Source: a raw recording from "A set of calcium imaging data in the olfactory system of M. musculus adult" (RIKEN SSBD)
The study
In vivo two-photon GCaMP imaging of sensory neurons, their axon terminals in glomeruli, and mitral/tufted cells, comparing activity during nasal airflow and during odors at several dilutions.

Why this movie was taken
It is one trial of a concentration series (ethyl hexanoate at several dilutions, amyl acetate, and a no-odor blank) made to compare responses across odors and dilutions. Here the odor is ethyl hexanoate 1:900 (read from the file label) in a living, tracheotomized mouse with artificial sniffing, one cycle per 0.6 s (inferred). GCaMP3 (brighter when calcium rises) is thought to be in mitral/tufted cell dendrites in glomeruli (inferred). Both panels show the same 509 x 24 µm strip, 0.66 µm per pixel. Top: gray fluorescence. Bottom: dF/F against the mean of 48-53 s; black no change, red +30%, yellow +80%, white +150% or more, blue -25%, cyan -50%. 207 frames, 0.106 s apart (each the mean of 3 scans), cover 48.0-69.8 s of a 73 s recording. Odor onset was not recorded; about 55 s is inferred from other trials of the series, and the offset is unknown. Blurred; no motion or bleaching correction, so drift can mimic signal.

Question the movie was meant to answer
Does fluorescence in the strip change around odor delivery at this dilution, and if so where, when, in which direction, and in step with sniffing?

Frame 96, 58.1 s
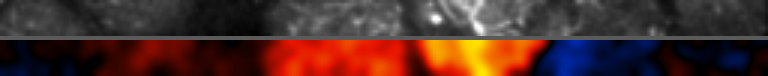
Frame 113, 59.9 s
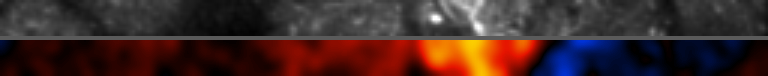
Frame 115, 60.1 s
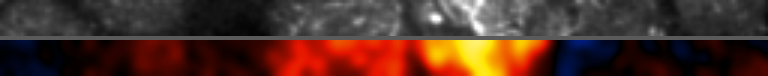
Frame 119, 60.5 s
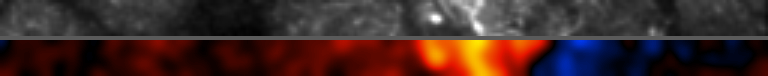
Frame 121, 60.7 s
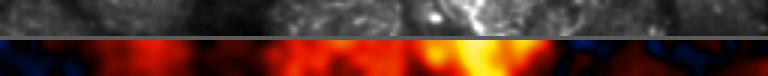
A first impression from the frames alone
A glomerulus is first slightly suppressed, then recruited sniff by sniff, and peaks at the end of the odor response. Frames: the domain sits slightly below baseline at 55.3-55.4 s, turns positive by 56.7 s, strengthens irregularly and steps up at 61.3 s (about +28%, locally +45%). At that moment the second glomerulus fails to refill while the first still does. At 62.0 s it is the strongest glomerulus in the strip. Inference: release from inhibition driven by the second glomerulus, slow facilitation of weak receptor input, or an off-type rebound. Prior glutamate imaging (cited in the notes) shows both adapting and facilitating input. That makes facilitation plausible, but it does not by itself explain the initial dip or the late step. The second and third trade places, so an inhibitory link between them is a testable idea.

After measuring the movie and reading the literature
A smell-suppressed glomerulus fires up when odor ends
In one mouse, a small olfactory-bulb region was briefly quieted by ethyl hexanoate, crept up during the odor, and jumped when the odor apparently ended; in the other trials it jumped at nearly the same time although a suspected neighboring region had already gone quiet or barely responded.

Whether the odor ended near 61.2 s, and whether inhibition causes the dip, cannot be tested here: there is no stimulus trace, repeat trial, input imaging or GABA block.

At ethyl hexanoate 1:900 the third domain does what the first reader described. It sits about 10% below baseline in the first sniff of the response, outside all 78 control sniffs (SD 3%, minimum -6%). It turns positive, climbs to about +28% late in the odor, then to about +50% around 61.3-62 s, when it outlasts both brighter neighbors. The whole domain changes together, shifts there are at most 0.2 pixel, and saturation is negligible. Averaging three scans, smoothing and the gray scale could alter amplitudes but do not create the order of events: the step stays at 61.1-61.9 s for three averaging widths in all odor trials. Subtracting the glow of the neighboring gap shrinks the growth and deepens the dip, yet keeps the sequence.

The proposed link to the second glomerulus is not supported as the trigger. The largest up-step falls between 61.1 and 61.8 s in 4 of 4 odor trials, and not in the one blank. The second glomerulus shuts off then in only 1 of those 4; in the others it was quiet by about 57 s, and at 1:8100 it hardly responded. Sniff-to-sniff changes of the two are uncorrelated, though with few sniffs. At least one other odor-driven region collapses near that time in each odor trial, so odor end is the simplest reading. Three things speak against a clean offset response: growth starts earlier in all three ethyl hexanoate trials, some regions stay active for seconds, and at 1:8100 the step is only somewhat larger than the onset rise.

Stronger ethyl hexanoate gives less response during odor, in order over three dilutions. The level just after is similar in all three. I withdraw the claim that the step itself scales with dose, since that depends on the averaging width. Amyl acetate holds the domain down and abolishes its sniff rhythm until the presumed offset. The blank drifts up near 63 s, so airflow may contribute to the amyl acetate overshoot. Inhibitory release, intrinsic rebound, washout through a more effective concentration, or the same pattern in the input all remain possible.

A sniff-phase delay of 60-73 degrees appears at all three dilutions, but other domains shift as well.

The nearest paper I opened already reports mouse mitral/tufted glomeruli that are suppressed during odor and rebound afterwards; non-monotonic concentration curves are common. What is left is one domain in one mouse, followed over three dilutions with one trial each. The source paper could not be opened.

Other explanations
1. Release from inhibition driven specifically by G2 (reader's seesaw). For: coincidence in the main trial; slow trends of G2 and G3 anticorrelate in the 3 ethyl hexanoate trials (r=-0.75, -0.57, -0.84; the middle one not significant). Against: no coincidence in the other 3 odor trials; sniff-to-sniff changes uncorrelated (r=-0.04, 0.00, -0.37, none significant; about 10 sniffs each, so weak power). About 5% as trigger of the step. A G2 share in the initial dip is not excluded: the dip is large in the 3 trials where G2 responds strongly and absent at 1:8100 where it does not, but other glomeruli vary with dose too.
2. Falling concentration passing through the range that excites G3 best (non-monotonic curve plus washout). For: late-odor response is larger at weaker dilution. Against: 1:8100 still steps up, needing an even lower optimum. A form of offset response; about 35% as the mechanism, against about 35% for circuit release or intrinsic rebound.
3. Facilitating sensory input. Explains slow growth, not the dip or the common-time step. Contributing, about 40%.
4. Suppression and rebound already present in the input. PMC8059884 finds mitral/tufted suppression nearly always accompanied by suppressed glutamate. Untestable here.
5. Airflow change at valve switching. For: the blank shows slow G4, G1 and R6 shifts between about 56 and 62 s, and G3 reaches +0.10 to +0.13 near 63 s. Against: blank G3 is +0.03 to +0.05 at 61.15-62.9 s versus about +0.45 with ethyl hexanoate. It may explain much of the Aa 1:100 overshoot (+0.08 to +0.16). About 7% for the main effect.
6. Drift, focus or scattered light. Against: sub-pixel shifts, whole-domain change, survival of haze subtraction. About 3%.

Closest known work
Nearest: PMC13066794 (opened passages): mouse mitral/tufted glomerular dendrites, 5 s odors; on and off patterns are anticorrelated, including rebound excitation of glomeruli suppressed during odor. Same: glomerulus suppressed, then active after odor. Differs: GCaMP6f, ten-trial blocks, fixed concentrations; authors say scaling with concentration is untested. Left as new here: one domain followed over three dilutions, single trials.
PMC11908152 (opened passages): nearly half of mitral/tufted glomeruli increase then decrease with concentration; explained by inhibition between glomeruli. Same: weaker dilution gives more excitation. Differs: passages read do not describe offset steps.
PMC8059884 (opened passages): facilitating, adapting, biphasic glutamate input; slow growth recruited at higher dose in weakly responding glomeruli. Same: slow growth. Differs: no offset rebound in passages read; suppression seen at the input.
PMC6397952 (opened passages): mitral/tufted units preferring concentration decrements. Same: response to a fall in odor. Differs: spikes, concentration steps.
PMC3578271 (not opened, abstract): juxtaglomerular cells coding odor offset.
Patterson 2013 odor afterimage: known only as a reference in PMC13066794.

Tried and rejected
Dose scaling of the offset step: withdrawn as a firm claim, depends on averaging width. Sniff-by-sniff G2-G3 coupling after differencing: no correlation. G2 shut-off as trigger: coincides in 1 of 4 odor trials. Motion: sub-pixel; the right end in Ehx 1:100 shifts 0.4 px, away from this domain. Scattered light: subtraction does not remove the sequence. Sub-regions all agree. A further repeat, file 10, was not available. Absolute sniff phase between files was not compared.

